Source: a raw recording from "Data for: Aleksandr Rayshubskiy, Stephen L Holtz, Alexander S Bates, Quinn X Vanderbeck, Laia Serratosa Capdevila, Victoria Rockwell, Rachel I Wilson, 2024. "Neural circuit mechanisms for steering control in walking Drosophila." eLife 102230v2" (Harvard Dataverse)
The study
The authors study neural circuits for steering in walking Drosophila. This part of the deposit holds 177 two-photon trials of the central complex, from four experimental and four control flies, apparently to test how activating P-EN1 neurons affects E-PG compass neurons.

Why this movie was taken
It is one routine trial (experimental fly 17, trial 13), not chosen for what it shows. File labels suggest GCaMP6f in E-PG neurons and the ATP-gated channel P2X2 in P-EN1 neurons; controls appear to lack the P-EN1 driver. The fly is alive, presumably tethered on a ball; walking is not shown. Top: green is inferred GCaMP6f, magenta the red detector (source unknown). Bottom: dF/F of the same field, black-red-yellow-white for 0 to 4.4, relative to each pixel's 20th percentile. The neuropil is unnamed (possibly the ellipsoid body seen obliquely). 250 frames, 0.2421 s each, cover 60.5 s. Inferred pump puffs (presumably ATP; dose and site unrecorded): 7.7, 17.1, 17.3, 32.5, 45.8 and 57.9 s. Each frame averages 3 volumes of 16 planes, so depths overlap; it is smoothed and not motion-corrected, so brain movement can alter dF/F. Pixel size and orientation are unknown.

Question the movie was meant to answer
Does the strength or position of calcium activity in the imaged neurons change during the trial, and is any change related to the puffs?

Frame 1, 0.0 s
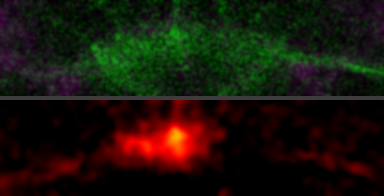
E-PG neurons are the fly's compass cells, and here one sector of their population is active before any puff. GCaMP6f fluorescence outlines the whole arched neuropil, but calcium is well above each pixel's own low level only in one patch, from the middle into one flank. The opposite flank sits near its baseline, so it is quieter rather than empty of neurites. Weaker signal follows thin lateral processes, possibly E-PG axons heading to the gall, although this first frame samples the tissue differently from the rest as scanning starts, so such faint signal is insecure.

In other work, E-PG dendrites tile the ellipsoid body and their activity forms a single "bump" that tracks heading; E-PGs drive P-EN neurons in the protocerebral bridge, and P-ENs, also tuned to turning, project back to neighbouring ellipsoid-body sectors and push the bump around as the fly turns (PMC5440168). This patch is probably that bump, if the neuropil is the ellipsoid body; the oblique, depth-averaged view prevents reading it as a heading.

Fly taste neurons do not respond to ATP unless P2X2 is driven in them (PMC7237442), so ATP should depolarize chiefly the P-EN1 cells expressing P2X2. The experiment asks whether that input moves or strengthens E-PG activity. Because the bump also follows walking and visual cues, spontaneous shifts before the first puff, near 7.7 s, will be the essential comparison.

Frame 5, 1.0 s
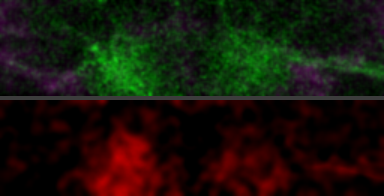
The E-PG activity moves without any puff: calcium falls in the middle of the neuropil and becomes concentrated in the already active flank. The first step, leaving the middle within a quarter second, is uncertain because the opening frame samples the tissue differently. The shift continues, however, from a compact patch high in the flank at 0.2 s to the whole flank, down to the lower edge of the field, by 0.5 s. The surrounding neuropil outline is stable over these later frames, so brain movement is an unlikely cause of that part.

The weaker dF/F does not mean those E-PGs are going silent. The flank's GCaMP6f fluorescence is at least as bright as before, but its reference level is probably higher. By 1.0 s the opposite flank also rises weakly, while the middle stays low.

If this is the ring, the bump has probably rotated, driven by the fly's own turning signals through P-ENs and by inhibition of the sector left behind. Faint activity in both flanks could mean it is heading for the part of the ring outside the field. Shifts this fast occur spontaneously, so movement after a puff will not by itself show a P-EN1 effect.

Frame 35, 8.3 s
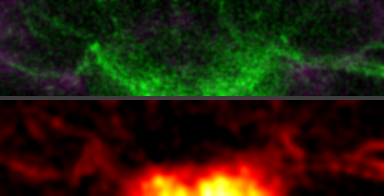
After the inferred first puff, E-PG activity leaves the first flank and sweeps along the lower border toward the opposite flank. The first flank is still strongly active at 7.8 s, as the puff falls. By 8.0 s it has emptied from the top and calcium is highest on the lower border, still toward that flank; by 8.3 s a band joins both flanks with its centre past the middle, while the upper middle stays low. The whole shift takes about half a second. It fits P-EN1 cells, depolarized through P2X2, pushing the bump through neighbouring sectors of the lower ring, but one puff cannot establish that.

The system was already restless. Activity left the first flank by 3.4 s, leaving the visible neuropil near baseline, then reappeared weakly in the opposite flank at 5.8 s and strongly in the first flank at 7.0 s. That surge preceded the puff, so high E-PG activity does not need it. GCaMP6f is no brighter in the band than in that flank, so its higher dF/F may partly reflect a lower reference.

Thin processes on both sides also brighten, probably as calcium rises in E-PG axons. The surrounding neuropil outline does not change, so tissue movement is not needed to explain the band.

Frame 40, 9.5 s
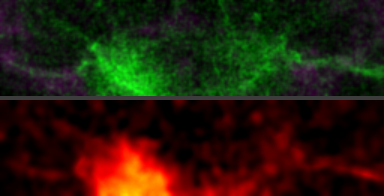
E-PG activity leaves the lower band and changes sides twice within half a second. The band holds until about 8.7 s and weakens by 9.0 s. At 9.2 s calcium rises again in the flank away from the bright edge spot, spreading up it as a diffuse patch while the rest of the band fades. By 9.5 s, about 1.8 s after the inferred puff, the flank beside the spot dominates instead: its GCaMP6f brightens while the other side falls close to baseline, as expected if inhibition lets only one sector stay strongly active.

This last change takes about one frame, with no intermediate position visible. The bump may have jumped, or swept quickly through ring sectors outside the field. The band's short life fits brief P-EN1 drive ending as ATP clears. The far flank's brief return suggests the driven sector could hold the bump only for a moment before E-PG/P-EN recurrence and the fly's own turning signals took over. A spontaneous shift explains it equally well.

Thin processes fade on both sides, and one branch of a lateral fork nearly disappears, probably as calcium falls in the axons of the cells that had been active.

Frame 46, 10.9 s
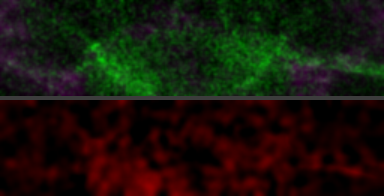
E-PG activity drains from the flank, upper part first. Calcium peaks at 9.7 s, then drops sharply over half a second. The upper flank has lost two thirds of its signal by 10.2 s, whereas the lower border toward the middle holds nearly steady from 9.9 to 10.7 s. Only then does the border dim too, and by 10.9 s the visible neuropil is close to baseline. The GCaMP6f still outlining both flanks is mostly resting fluorescence.

A bump rotating into ring sectors below the field, with inhibition quieting those it left, would empty the flank in this order. The early fall is about as fast as GCaMP6f usually clears, so spiking there probably stopped abruptly. A bump that simply weakened, losing its upper edge first, would look similar, and the unseen lower ring leaves the choice open.

No puff falls in this interval, and the field emptied similarly at 3.4 s before any ATP, so the fly's own turning is explanation enough.

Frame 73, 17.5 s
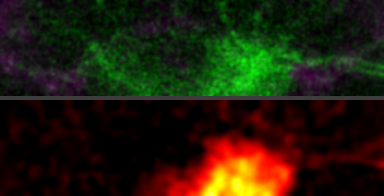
E-PG activity appears abruptly in the flank away from the bright edge spot, starting with the inferred puffs at 17.1 and 17.3 s. Before that, calcium was low: a weak patch beside the spot peaked at 11.6 to 11.9 s, faint activity crossed the upper arch at 13.1 to 14.1 s, and weak activity returned to the spot's side from 15.3 to 16.5 s. By 17.0 s only a trace remained, at the top of the arch. The bump was probably weak, or centred outside the field, perhaps in a fly that was hardly walking.

The far flank is at baseline at 17.0 s, weakly active at 17.3 s, within about 0.3 s of the first pulse, and strong at 17.5 s. Raw GCaMP6f brightens with it there and along the lower border, so a low reference cannot explain the rise. The spot's flank stays at baseline, as expected if inhibition suppresses the losing sector. ATP-driven P-EN1 excitation could act this quickly, and this sector overlaps the band after the first puff, which strengthens the case. A spontaneous jump remains possible, but here activity grows in place rather than sweeping across from an existing bump.

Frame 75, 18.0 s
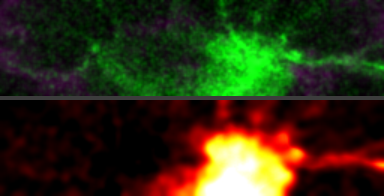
The newly active E-PG sector strengthens in place rather than moving on. Over half a second, GCaMP6f brightens throughout the flank and dF/F reaches the top of its scale along the lower border, while the opposite flank stays near baseline. GCaMP6f usually rises within a frame or so, so this climb probably reflects continuing or increasing E-PG spiking, not just indicator lag. Lingering ATP acting on P-EN1 cells could sustain it, as could E-PG/P-EN recurrent excitation once the sector has won. Inhibition would keep the rest quiet.

The lateral process on the active side and a bead at its root brighten too, as expected if calcium rises in these cells' axons. But in other work neighbouring E-PG wedges send axons to opposite sides, so a one-sided response is not simply explained; tilt or movement in depth may contribute. The strong rise soon after two puffs supports a P-EN1 effect, but a spontaneous surge remains possible.

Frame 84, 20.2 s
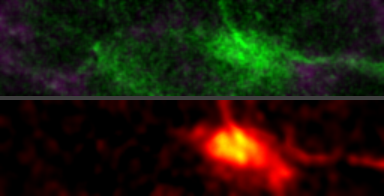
The E-PG surge peaks, subsides and leaves a smaller active patch in the same flank. dF/F is highest near 18.5 s, about 1.2 s after the second inferred puff. By 19.0 s the upper flank has weakened while the lower border stays intense, and by 19.4 s both are much lower. Calcium then holds and slightly recovers in the upper flank as the lower border approaches baseline, with GCaMP6f brightening there through 20.2 s.

The decline over roughly a second fits P-EN1 drive fading as ATP clears. Recurrent E-PG/P-EN excitation could then sustain the smaller bump, while inhibition keeps the opposite flank near baseline. The shift from border to upper flank is probably a short move around the ring, perhaps back from P-EN1's push or with the fly's own turning. After the first puff, too, activity returned briefly to this flank once the border band faded.

Thin processes follow the neuropil with a delay: the bead at the lateral process's root peaks about half a second later, and the process on the quiet side brightens modestly until about 19.2 s. Axonal calcium in neighbouring E-PGs, which project to opposite sides, could explain both. The neuropil's outline does not change, so movement in depth is a weaker explanation.

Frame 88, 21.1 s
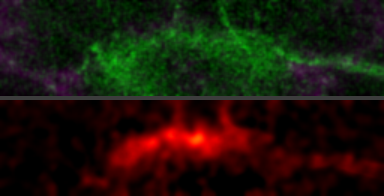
E-PG activity now travels along the upper arch, from the flank active since the last puffs toward the one beside the bright edge spot. Until 20.7 s the patch holds its place and weakens only slightly, while calcium begins to rise ahead of it. By 20.9 s the trailing flank is shrinking and the upper middle is rising. By 21.1 s a weaker, broader band reaches the opposite flank, where raw GCaMP6f also brightens.

Unlike the earlier abrupt switches, this shift shows intermediate positions, as expected if neighbouring E-PGs are recruited in turn while inhibition quiets those behind. It continues the earlier border-to-upper-flank shift, strengthening the case for rotation. A second process entering from above appears as the middle activates, perhaps neurites of newly recruited cells, though movement in depth could also reveal it.

Nearly 4 s after the last inferred puff, the fly's own turning is the likelier driver, but lingering P-EN1 effects remain possible. The breadth may partly reflect GCaMP6f's slow decay.

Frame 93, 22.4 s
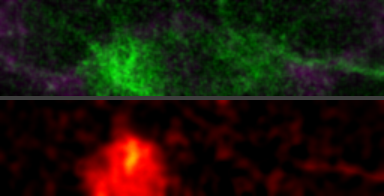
E-PG activity completes its traverse of the visible arch and re-forms as a strong, compact patch in the flank beside the edge spot. The shift is uneven: until 21.9 s a weak band lingers over the upper middle, losing its far end while its peak stays near the top of the arch. By 22.1 s the middle has dwindled to a remnant as the flank rises, and by 22.4 s calcium there climbs steeply down to the lower border. Raw GCaMP6f brightens with it, so this is more than a low reference.

If this is the ring, the bump has probably rotated onward in the same direction, with inhibition clearing the middle as recurrent excitation strengthens the new sector. The pause and surge could reflect the fly slowing, then turning or walking faster. The upper processes fade, so movement in depth may contribute.

The surge comes about 5 s after the last inferred puff, so brief P-EN1 drive is an unlikely trigger. Rapid strengthening alone, as after the puffs, is therefore weak evidence for an ATP effect.

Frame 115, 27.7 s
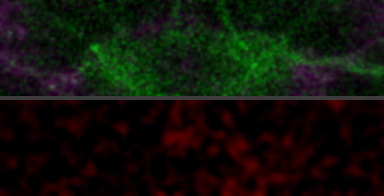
E-PG activity persists in the flank beside the edge spot for about 3 s, then declines in steps and disappears without a puff. While it persists it fluctuates: calcium dips at 23.3 to 23.7 s, recovers along the lower border by 24.1 s, reaches briefly over the top of the arch at 24.5 s, and at 25.0 s peaks as a compact patch higher in the flank. A bump held in one sector could wander like this, with its gain varying as the fly's walking or turning changes.

The upper flank then weakens, leaving activity toward the lower border. That remnant dims at 26.7 s, revives at 27.0 to 27.2 s as a patch on the border, and is gone by 27.7 s. Like the exit at 10 s, the border outlasts the upper flank, so the bump may again have rotated out of view, though simple weakening remains possible. The revival argues against one smooth decay. By 27.7 s GCaMP6f mostly outlines resting neuropil, and faint signal in the middle and opposite flank barely exceeds background.

The far lateral process is elevated through 25.0 s and again at 27.2 s, when the flank revives, as expected if it carries axons of active E-PGs.

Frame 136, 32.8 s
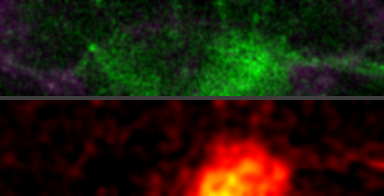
E-PG activity appears in the flank away from the bright edge spot, in the first frame after the inferred 32.5 s puff. Beforehand the population was quiet: weak patches beside the spot came and went at 28.9, 30.1 and 31.8 s, alternating with faint activity over the upper arch, and by 32.3 to 32.6 s only a trace remained at the top of the arch. The far flank is at baseline at 32.6 s. By 32.8 s raw GCaMP6f brightens strongly there down to the lower border, while the spot's side falls to baseline, as expected if inhibition lets the newly driven sector win.

This is nearly the sector that lit up after the 17 s puffs, and it overlaps the first puff's band. In other work, activating P-ENs reliably raises E-PG calcium (PMC5440168); a fixed pipette would excite the same P-ENs each time and so recruit the same E-PG sector. Repetition and an onset within about 0.4 s of the puff strengthen that reading here. The neuropil's outline and the edge spot stay put, so brain movement cannot explain the rise.

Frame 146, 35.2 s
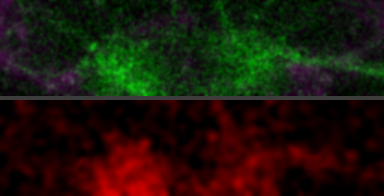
E-PG activity surges in the far flank, falls, re-forms there as a smaller patch, and only then switches sides. dF/F saturates along the lower border by 33.3 s, about 0.8 s after the puff, and GCaMP6f brightens with it. By 34.0 s the upper flank has weakened and a band reaches along the border toward the spot's side, resembling the first puff's response. From 34.3 to 35.0 s calcium recovers in the far flank and spreads up it while the border dims, much as after the 17 s puffs. At 35.2 s that patch drops by more than half within a frame, and weak activity occupies the spot's flank instead. No path over the upper arch is visible.

This order fits a brief P-EN1 drive recruiting similar E-PG sectors each time, then releasing a bump that recurrent circuitry holds nearby until the fly's own turning signals move it.

The bead at the lateral process's root peaks a frame after the flank and outlasts it, and the opposite process brightens although its flank is quiet; both fit axonal calcium from neighbouring E-PGs. The tissue shifts detectably only near 34.0 s, so movement may exaggerate the band then, but hardly explains the surge or the later patch.

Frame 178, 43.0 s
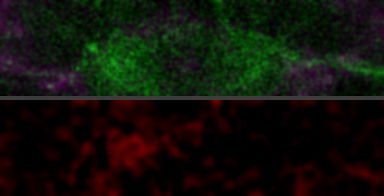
E-PG activity in the edge spot's flank flares twice and then sinks into a quiet state. Calcium there peaks at 35.5 s, falls by 36.2 s, and surges again at 36.9 s as a compact patch higher in the flank, without a puff. It then fades over about a second while drifting up the arch: by 37.4 to 37.7 s a weak band reaches the upper middle, and by 38.4 s little is left. A faint patch returns at 39.6 to 39.8 s. From 40.6 to 42 s dF/F is barely above background, while GCaMP6f still outlines resting neuropil in both flanks.

The intermediate positions suggest a weakening bump rotating toward the top of the arch. In other work, the amplitude of the E-PG bump varies with the fly's turning speed (PMC5440168), so the two flares may mark brief turns and the quiet spell a fly that is hardly turning or walking; the movie does not show which.

By 43.0 s a modest patch returns to the spot's flank without a puff. Weak activity in this flank and over the upper arch also preceded the 17 s and 32.5 s puffs, so the network has returned to a similar low state.

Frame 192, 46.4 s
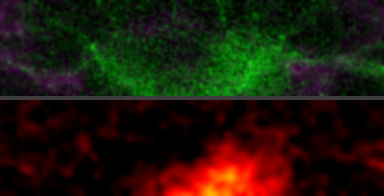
E-PG activity again surges in the flank away from the edge spot, following the inferred 45.8 s puff. At 45.9 s this sector was still near baseline; at 46.2 s it rises faintly, 0.2 to 0.4 s after the puff, and by 46.4 s GCaMP6f brightens through the flank and dF/F climbs highest along the lower border toward the middle. Starting from an almost silent field, this is a clear view of the onset. The delay fits ATP reaching P-EN1 cells, which then excite E-PGs. Much the same sector has now responded to each puff or pair, making coincidence less likely, although dose and driverless controls are not shown here.

Beforehand, a weak patch beside the spot came and went, strengthened at 44.9 to 45.2 s, slid to the top of the arch at 45.4 s and faded by 45.9 s. That departure began before the puff, so neither ATP nor inhibition from the new sector is needed to explain it; a weak bump was probably already rotating away. A smaller loss at 44.2 s also came without a puff. The neuropil's outline is unchanged through the far flank's rise, so tissue movement cannot easily explain it.

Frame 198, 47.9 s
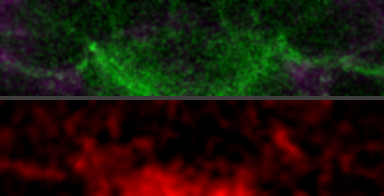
E-PG activity peaks in the puff-responsive flank and then drains along the lower border toward the edge spot's side. dF/F saturates at 46.9 to 47.1 s, about 1 s after the inferred puff, with GCaMP6f equally strong. The upper flank empties first; by 47.4 s a band spans the border, and by 47.9 s its weak remnant is centred near the middle, reaching into the spot's flank.

This rise, collapse and band again match the 17 s and 32.5 s responses, fitting brief P-EN1 drive that fades as ATP clears. The remnant's shift suggests the bump is rotating back through the lower ring, though unequal decay across a broad active zone would look similar.

Beads at the lateral process's root peak about one frame after the flank and outlast it, and the process on the opposite side brightens too, peaking at about 47.1 s. Slower axonal calcium in E-PGs projecting to both sides fits this. Both flanks narrow into oblique bands, but the surrounding neuropil outline stays put, so the bands more likely show which neurites hold calcium than a shift of the tissue.

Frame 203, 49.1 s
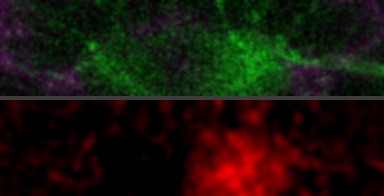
E-PG activity reverses course and re-forms in the puff-responsive flank without a new puff. At 48.1 s calcium along the lower border shifts back from the middle toward that flank. By 48.4 s it is a compact patch there, which then spreads up the flank through 49.1 s. Raw GCaMP6f brightens with it as the edge spot's flank dims and the middle falls to baseline, as expected if inhibition again leaves one winning sector. The earlier suggestion that the bump was returning to the spot's side therefore fails, or that drift was brief.

This comes 2 to 3 s after the inferred puff and stays well below the puff peak, at about a third of it. Similar smaller patches formed in this flank after each earlier puff or pair, near 9.2, 20 and 34.7 s, so the re-formation looks like a regular part of the response. Recurrent excitation probably stabilizes the bump near where P-EN1 drive left it, though residual ATP or the fly's own turning could contribute. The upward spread is probably a short move around the ring, since the tissue outline is unchanged.

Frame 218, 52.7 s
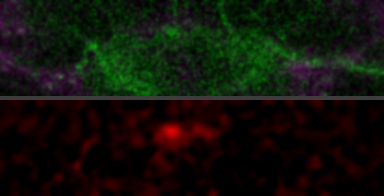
E-PG activity lets go of the puff-responsive flank and re-forms, much weaker, over the upper arch. The flank fades by 49.6 s and is near background by 50.3 s. A faint band then joins it to the top of the arch at 51.0 s, strengthens at 51.5 s and weakens again. By 52.7 s the flank end has gone, leaving a small focus at the top with a short tail.

The bump has probably weakened, then rotated up from where P-EN1 drive left it. A similar route followed the 17 s puffs, about 4 s later, but not the 32.5 s puff, so it is not a fixed after-effect. At 5 to 7 s after the puff, the fly's own turning is the likelier driver, and low activity may mean little walking.

The focus is less certain: it is strongest when a fine process entering from above and a bead at its base are visible, so movement in depth may sharpen it. The edge spot's flank has clear GCaMP6f but background dF/F, so those E-PGs have not become the winning sector.

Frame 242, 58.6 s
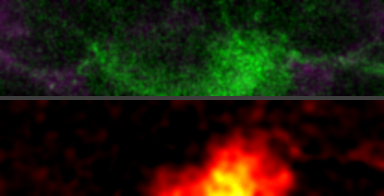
The puff-responsive E-PG sector surges for a final time after the inferred 57.9 s puff. For 5 s beforehand the population was weak: a faint focus at the top of the arch waxed and waned, strongest from 56.9 to 57.3 s, and by 57.6 s weak activity reached only toward the edge spot's upper flank before fading. The opposite flank is close to baseline at 58.1 s and rises at 58.3 s, 0.2 to 0.4 s after the puff. By 58.6 s its GCaMP6f brightens strongly, dF/F climbs highest at the lower border, and the faint upper activity is gone, as expected if inhibition favours the newly driven sector.

P-EN1 drive can therefore probably recruit this sector without a strong existing bump, and the repeated location makes a spontaneous jump still less likely. The puff might also startle a resting fly into walking, raising E-PG activity generally, but that would less readily explain the same sector each time. The neuropil's outline does not change, so tissue movement is an unlikely cause; driverless controls are needed to exclude non-P-EN1 effects.

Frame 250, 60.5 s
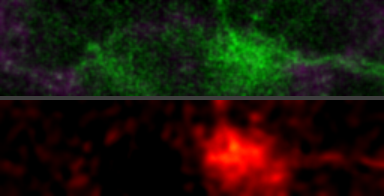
E-PG activity peaks and collapses, then settles as a smaller patch higher in the same puff-responsive flank. dF/F peaks along the lower border from 58.8 to 59.3 s, about 1 s after the inferred puff, and the upper flank weakens by 59.5 s. The border fades through 59.8 s, and by 60.3 s a moderate patch with bright GCaMP6f occupies the upper flank, holding at 60.5 s.

This closely repeats the sequence after the 17 s puffs, fitting brief P-EN1 drive followed by a bump that recurrent excitation maintains nearby. Beads at the lateral process's root peak just after the flank and are dimming by 60.5 s. The surrounding neuropil outline is steady, so the upward shift is probably a short move of the bump around the ring.

Across the trial, every puff or pair was followed by strong E-PG activity in one consistent region, a fall, and a smaller patch re-forming in the same flank about 1.5 to 3 s after the puff. How long that patch lasted varied, from about a frame after the first puff to more than a second. P-EN1 drive therefore probably sets the bump's position only briefly, pending driverless controls.

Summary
E-PG neurons represent heading as a bump of activity. In other work, P-EN neurons excite E-PGs and shift the bump as the fly turns (PMC5440168). Here, probably in an obliquely viewed ellipsoid body, E-PG calcium was usually concentrated in one sector but rarely stayed put. Before any puff, activity moved into the edge spot's flank (by 0.5 s), disappeared by 3.4 s and surged there again at 7.0 s.

After the first puff, activity swept from that flank along the lower border toward the opposite flank (8.0 to 8.5 s). After the 17, 32.5, 45.8 and 57.9 s puffs, the opposite flank and lower border surged in place, peaking roughly 1 s later. All five responses then fell and a smaller patch re-formed in the opposite flank (9.2, 20.2, 34.7, 49.1, 60.5 s). What followed varied: activity switched to the spot's flank (9.5, 35.2 s), crossed the upper arch (20.7 to 22.4 s) or weakened there (51.0 s). The population was nearly quiet around 27.7 s and from 40 to 42 s, and weak before the last puff.

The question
Yes, both strength and position change, and the movie strongly links one change to the puffs. The far lower sector rose within about 0.5 s of every puff or pair, reaching a mean dF/F of 1.9 to 3.8; outside the 4 s after puffs it never exceeded 0.4. Another trial of this fly showed the same sector responding to all four of its puffs, and a second experimental fly also had one consistent responding sector.

Spontaneous movement and surges elsewhere (0.5, 7.0, 22.4, 36.9 s) show that puffs are not required for E-PG activity, and a driverless control fly also switches flanks. Its puff times are unknown, so P-EN1 causation still lacks a puff-aligned control. The outline of the surrounding neuropil changes detectably only in the first frame, as scanning starts, and briefly near 34.0 s, so brain movement does not explain the surges.

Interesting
1. The response may depend on the bump already present. When the spot's flank was strongly active (7.8 s), activity swept through the lower border in about half a second and the far peak was the smallest (1.9). When the ring was weakly active, the far sector rose in place (2.5 to 3.8). Competition with an existing bump could explain this. Confidence is low to moderate, because only one puff met a strong bump and dose is unknown. Repeating identical puffs with the bump at known positions would test it.

2. The same sequence of surge, border band and smaller re-formed patch followed every puff, but the patch lasted from about one frame (9.2 s) to more than a second (19.6 to 20.9, 48.4 to 49.6 s). Recurrent E-PG/P-EN excitation may hold the imposed position until the fly's own turning moves it. The sequence is clear, but its cause is a guess. Recording walking, and puffing in darkness during rest and turning, would test it.

3. Thin processes on both sides brightened after every puff although only one flank surged, and beads at the active side's root peaked about 0.2 to 0.5 s after the neuropil. E-PGs of neighbouring wedges project to opposite sides, so axonal calcium could explain this. Confidence is moderate, because the processes are not identified. Sparse labelling of E-PGs with faster imaging would test it.

